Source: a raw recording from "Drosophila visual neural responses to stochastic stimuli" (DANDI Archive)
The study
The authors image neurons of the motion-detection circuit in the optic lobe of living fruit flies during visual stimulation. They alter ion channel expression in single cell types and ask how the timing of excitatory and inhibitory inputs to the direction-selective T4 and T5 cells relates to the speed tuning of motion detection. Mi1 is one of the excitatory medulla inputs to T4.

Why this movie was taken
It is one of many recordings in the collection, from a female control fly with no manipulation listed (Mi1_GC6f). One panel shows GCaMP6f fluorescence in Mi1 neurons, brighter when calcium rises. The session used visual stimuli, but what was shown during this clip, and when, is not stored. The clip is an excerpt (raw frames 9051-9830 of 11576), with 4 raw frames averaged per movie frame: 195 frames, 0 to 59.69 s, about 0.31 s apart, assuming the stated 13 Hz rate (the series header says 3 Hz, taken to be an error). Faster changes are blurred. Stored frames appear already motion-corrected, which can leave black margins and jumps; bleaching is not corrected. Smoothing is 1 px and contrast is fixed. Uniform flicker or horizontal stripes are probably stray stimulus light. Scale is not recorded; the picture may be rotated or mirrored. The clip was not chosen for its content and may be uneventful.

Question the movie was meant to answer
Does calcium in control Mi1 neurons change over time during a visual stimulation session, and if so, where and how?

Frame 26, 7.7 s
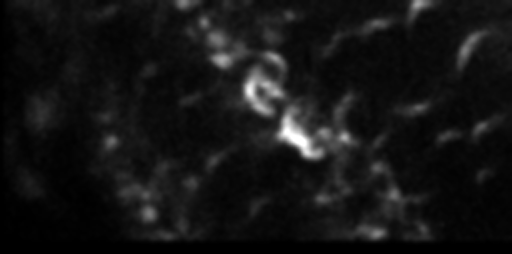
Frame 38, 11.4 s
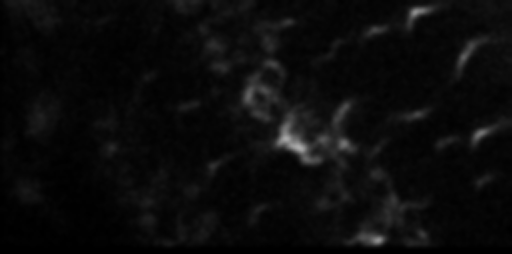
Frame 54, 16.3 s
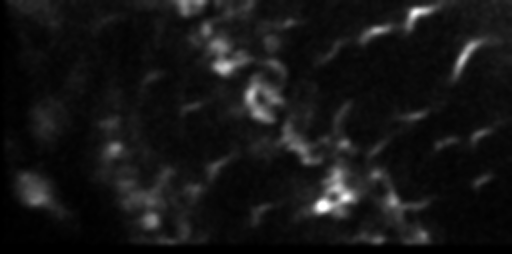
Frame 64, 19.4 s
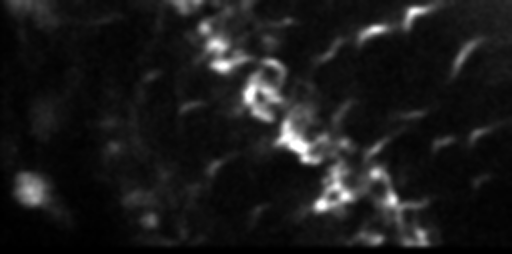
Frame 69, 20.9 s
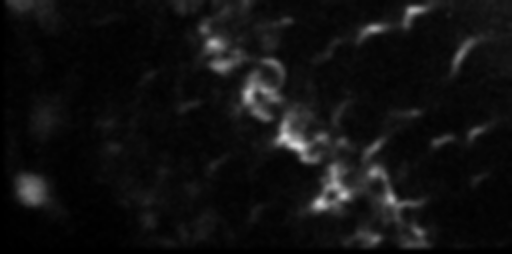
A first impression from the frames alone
One Mi1 column drops out of whole cycles while its neighbours respond. Seen: this cluster is nearly absent at 8.3-11.7 s and 47.4-53.2 s, while the linking arbor beside it is bright and sharp. It is among the brightest structures at 0, 16.9, 30.2, 38.2 and 57.8 s. Known: Mi1 is columnar and reports local light increases. Inference: gain here depends on epoch and is not a fixed label difference. Defocus is a weak explanation because the adjacent arbor keeps its shape. Local contrast that differs between epochs is likeliest. Surround inhibition of this column by its active neighbours is a more unusual option.

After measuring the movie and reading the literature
One fly visual cell sits out some cycles
In one fly's motion-detection circuit, a cluster of Mi1 branches, together with a distant cell body that is probably its own, stayed near baseline in 2 of 6 activity cycles while neighbouring branches lit up; the simplest but untested reason is that its own patch of the scene was not bright then.

What cannot be tested comes first: the stimulus log is not stored, so whether local light was absent, or gain was lowered, cannot be measured. The cause below is inferred.

Mi1 is a columnar ON cell of the fly medulla, looking at a small patch of the visual field (established knowledge). A row of bright Mi1 arbors here rises about every 10 s. One cluster stays low in 2 of 6 cycles, peaking at 0.28 and 0.14 of its range, while the linking arbor beside it reaches 0.96 and 1.00. At 8.3-11.7 s and 47.4-53.2 s the cluster sits at 872 and 903 units, near its dark-gap 737, against more than 4000 in good cycles. The first silent cycle contains a small early rise.

The best evidence lies outside the cluster. A soma-like spot about 300 px away follows the same course (r 0.94, 0 of 180 circular shifts as high), is flat in the same cycles, and stays linked after removing ten other regions (partial r 0.85). I infer one Mi1 cell, silent as a whole, though no process joining them is visible. With inner structure kept and full recovery, focus loss and bleaching are unlikely. Averaging over 0.31 s should not hide a response of several seconds.

The first reader's picture of one exceptional column is too narrow. The next arbor is weak in cycles 5, 35 and 55, and the link itself is briefly silent at 0.6-2.5 s. All 5 other movies contain independent silences (4 to 33 runs), above a common-drive null (at most 3). Their stimuli are unknown and their regions are not proven single cells.

Local light in each cell's receptive field is the simplest cause (about 80%). Published Mi1 recordings show sustained ON calcium and limited receptive fields. Neighbour activity is not sufficient: with both flanking arbors high, the cluster was 0.95 at 19.7 s and 0.13 at 49.8 s, and the soma's slope on neighbours in silent cycles is weakly positive, although soma-link alone is -0.01 and -0.18. A conditional or wide surround remains possible, because calcium near its floor may hide inhibition.

Two results sit less comfortably. Fast fluctuations are shared by all regions, which could mean partly common light. The cluster's cycles also alternate low and high, with permutation p 0.029, but 0.10 on full cycles and not significant among nine regions; a 60 s excerpt cannot decide this.

The source paper could not be opened; only its abstract was read. Beyond PMC13211874, only this instance is new: an ordinary example of columnar coding, in one probable cell.

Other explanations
1. Surround inhibition by active neighbours as main cause, about 10%. Deciding test (stimulus with known local and surround light): not runnable. For: silent beside bright neighbours; surround inhibition has been described for medulla cells. Against: with both flanking arbors high the cluster is 0.95 at 19.7 s and 0.13 at 49.8 s; the soma, far from spill-over, has a positive slope on neighbour activity inside both silent cycles (r 0.33 and 0.35); cluster-link r is 0.18 and 0.40 and cluster-beyond 0.58 and 0.41 there, though soma-link is -0.01 and -0.18. No dip below the darkest gap: cluster 867-1069 silent, 655-1015 dark; soma 344-372 and 304-379. GCaMP near its floor may hide inhibition, and positive slopes may come from the shared fluctuation, so a conditional or wide surround is not excluded.
2. Cell-intrinsic or state-dependent gain, including every-other-cycle responding, about 8%. Test: repeats of one stimulus; not runnable. For: cluster means alternate over seven windows (0.42, 0.07, 0.53, 0.15, 0.50, 0.04, 0.82), permutation p 0.029, soma 0.057. Against: p 0.10 for the five full cycles alone; the smallest of nine regions tested, so not significant after correction; chosen afterwards; an alternating stimulus gives the same.
3. Focus, motion correction, bleaching: under 2%. No calcium-insensitive marker exists here, so this rests on inner structure, the soma and recovery.
4. Stray light: under 1%; background about 60-130 units against thousands.

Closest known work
Nearest: PMC13211874 (opened). GCaMP6f in Mi1: calcium rises at full-field light onset, holds a plateau, returns to baseline at light off; noise-bar receptive fields have mean width 16.4 deg (59 control cells). Same: cell type, indicator, sustained ON response, limited field. Differs: averages over cells; no single-cell silent cycles. It suggests C2 may contribute surround inhibition, yet silencing C2 left the Mi1 spatial field unaltered.
PMC8891015 (opened): patch recordings in 2.8 deg binary noise; Mi1 voltage is positively correlated with luminance in a mapped field. Same: local ON drive. Differs: voltage, single-cell patching.
PMC6823504 (opened): Mi1 arbors treated as ROIs of different cells at about 13 Hz. Same: cell, arbor-as-cell reading, frame rate. Differs: voltage and glutamate indicators, full-field stimulus.
PMC8371135 (opened): local fields and centre-surround in Tm9, not Mi1.
PMC6079023 (opened): L1 inhibits Mi1; Mi1 depolarises to light increases.
PMC11450186 (opened): only a Methods passage listing genotypes matched; not used.
PMC10882054 (not opened): variable function of Tm9; a lead only.
Left as new: only this instance, 2 silent cycles of 6 in one probable cell. No new principle.

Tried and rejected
Neighbour suppression by binning on link and beyond: cluster spans 0.01-0.95 and 0.07-0.95 in the two highest bins; rejected as a sufficient cause only. Alternation: p 0.029 uncorrected, best of nine regions, 0.10 on full cycles; not claimed. Half-maximum onsets were listed and not tested formally for a travelling pattern; the soma-side region leftlow is earliest in most cycles. High-pass correlation to detect common flicker: positive throughout, background included, so ambiguous. Fast residual size in the cluster does not scale with brightness (0.159 of mean silent, 0.051 active), which does not settle its origin. Whole-ROI structure test r 0.57 went against in-plane dimming; replaced by the inner patch, 0.90-0.96.
PROCESSING. Averaging 4 raw frames (0.31 s) may blunt brief responses but should not hide a response of several seconds in the same arbor, which is seen in other cycles (inference). Linear projection does not apply; it is one plane. Fixed contrast and gamma were linearised; clipping lowers peaks only. The 60 s excerpt could have produced the apparent pattern of which cycles fail, since it holds 6 cycles of an unknown sequence; it could not have produced the two silences.

